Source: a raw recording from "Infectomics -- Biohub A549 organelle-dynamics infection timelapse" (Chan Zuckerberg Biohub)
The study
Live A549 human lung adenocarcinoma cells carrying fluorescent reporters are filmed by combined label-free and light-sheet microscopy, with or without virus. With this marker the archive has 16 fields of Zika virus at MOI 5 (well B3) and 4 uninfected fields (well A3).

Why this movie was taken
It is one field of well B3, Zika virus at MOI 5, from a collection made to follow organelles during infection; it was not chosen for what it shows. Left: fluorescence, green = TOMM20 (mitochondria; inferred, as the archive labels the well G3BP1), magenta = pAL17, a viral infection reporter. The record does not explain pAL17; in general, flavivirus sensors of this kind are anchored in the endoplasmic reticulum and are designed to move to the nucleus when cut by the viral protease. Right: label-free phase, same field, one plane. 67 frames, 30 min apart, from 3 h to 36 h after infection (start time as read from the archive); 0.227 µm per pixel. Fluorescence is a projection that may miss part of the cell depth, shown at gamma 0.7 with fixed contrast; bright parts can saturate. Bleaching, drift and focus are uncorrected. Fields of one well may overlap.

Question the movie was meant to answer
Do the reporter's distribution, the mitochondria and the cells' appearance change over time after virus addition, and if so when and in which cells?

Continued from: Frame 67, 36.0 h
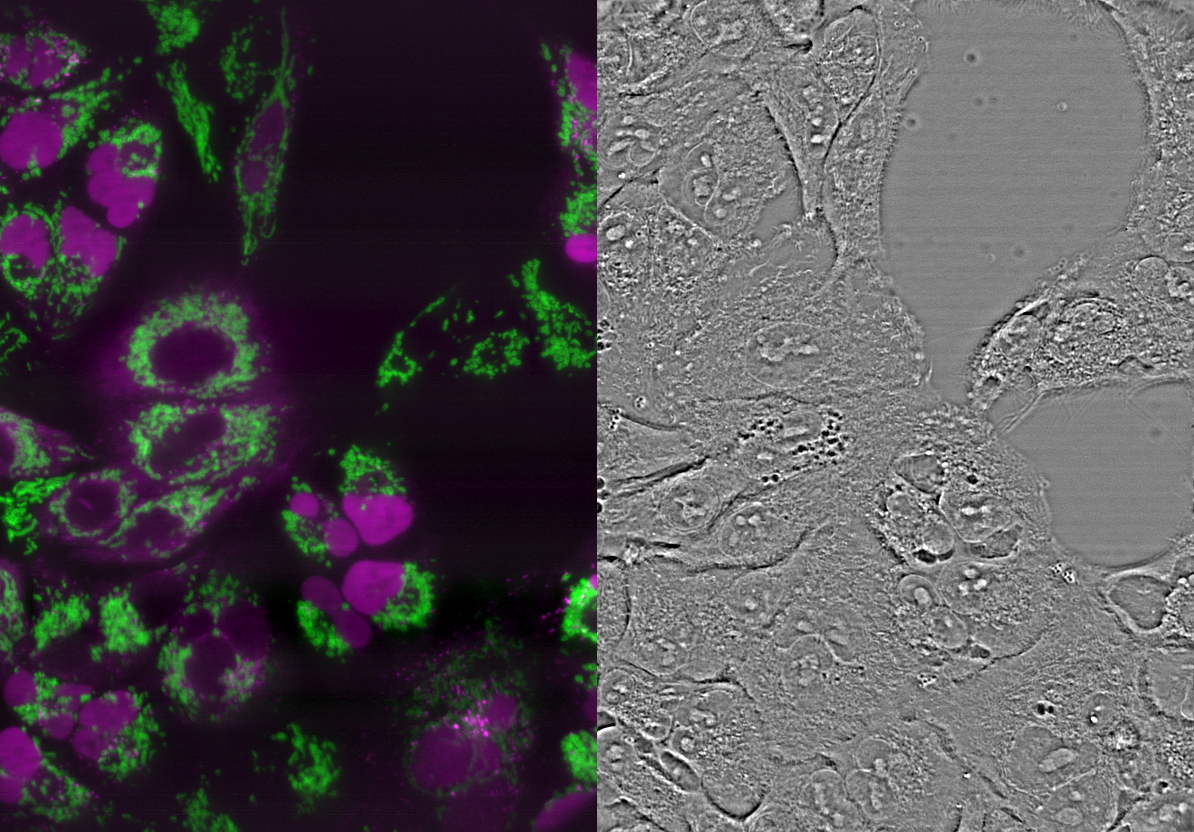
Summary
Zika RNA is translated at the ER, where its protease should free an ER-anchored reporter to enter the nucleus. From 3 to 13 h, A549 cells moved, closed gaps and divided repeatedly. At mitosis the smooth nuclear pAL17 pool dispersed and could return within about an hour of cleavage (9.5-11 h), so a moderate nuclear signal is baseline; uninfected A549 cells show it too.

From about 14 h, cells moved pAL17 from cytoplasm to nucleus one after another. Nuclear signal passed the cytoplasmic level at about 14 h in the right-hand pair, 15 h in the elongated cell, 16 h in an upper-left pair, 21.5 h at the lower left and 24 h in the upper island. It reached several times the cytoplasmic level as the cytoplasm emptied. The two central cells stayed dim to 36 h. Vacuoles came and went, cells lacking visible pAL17 still divided at 16 and 30.5 h, and the right-hand cluster began to contract from about 32 h.

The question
Yes for the reporter. It moves lastingly into the nucleus in a growing subset of cells from about 14 h. No nucleus measured reached twice its cytoplasm before 17 h; most measurable ones had by 33.5-35.5 h. None did in two uninfected fields, while a second Zika field showed the same change. The right-hand pair was not seen to divide, and the upper-left and lower-left cells changed hours after their mitoses, so re-import after division is not the cause. Protease cleavage is the best explanation: a similar reporter is cut by Zika protease and stays out of nuclei in mock cells (PMC9640912). The viral protein itself is not imaged here.

Mitochondria do not visibly collapse. They sit to one side of many bright nuclei, but this began before the rise and also occurs in uninfected cells. Late on, the TOMM20-covered area beside the right-hand pair shrinks by 40-50% (28-36 h) while a dim central cell keeps its own; focus may contribute. Phase shows gaps or vacuole-like spaces in that cluster from 32.5 h. Dim cells are probably uninfected or delayed, and reporter-negative ones undecided.

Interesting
1. Neighbours exposed to the same virus switch at different times, from 14 to 24 h, and some not by 36 h. Unequal virus uptake, innate defence, reporter level or spread from neighbours could explain this. The staggering is clear; its cause is a guess. Track nuclear-to-cytoplasmic ratios, then stain viral NS3 or envelope protein in the same cells.

2. Many bright nuclei are lobed, which looks like viral deformation but mostly is not: several were lobed straight after mitosis (5-14 h), hours before the rise, a dim cell is lobed throughout, and uninfected fields contain lobed nuclei. Infection could still deepen notches, as in the right-hand pair at 28 h. Measure nuclear outline against reporter ratio, with lamin and ER labels.

3. The lower central cell gathers phase-dark vesicles twice (16.5-21.5 h and 30-36 h) with no nuclear rise, and uninfected cells can do the same, so vesicles do not mark infection. Whether these are endosomal vacuoles or lipid droplets is open. Test with dextran uptake, LAMP1 and a lipid dye, with and without virus.

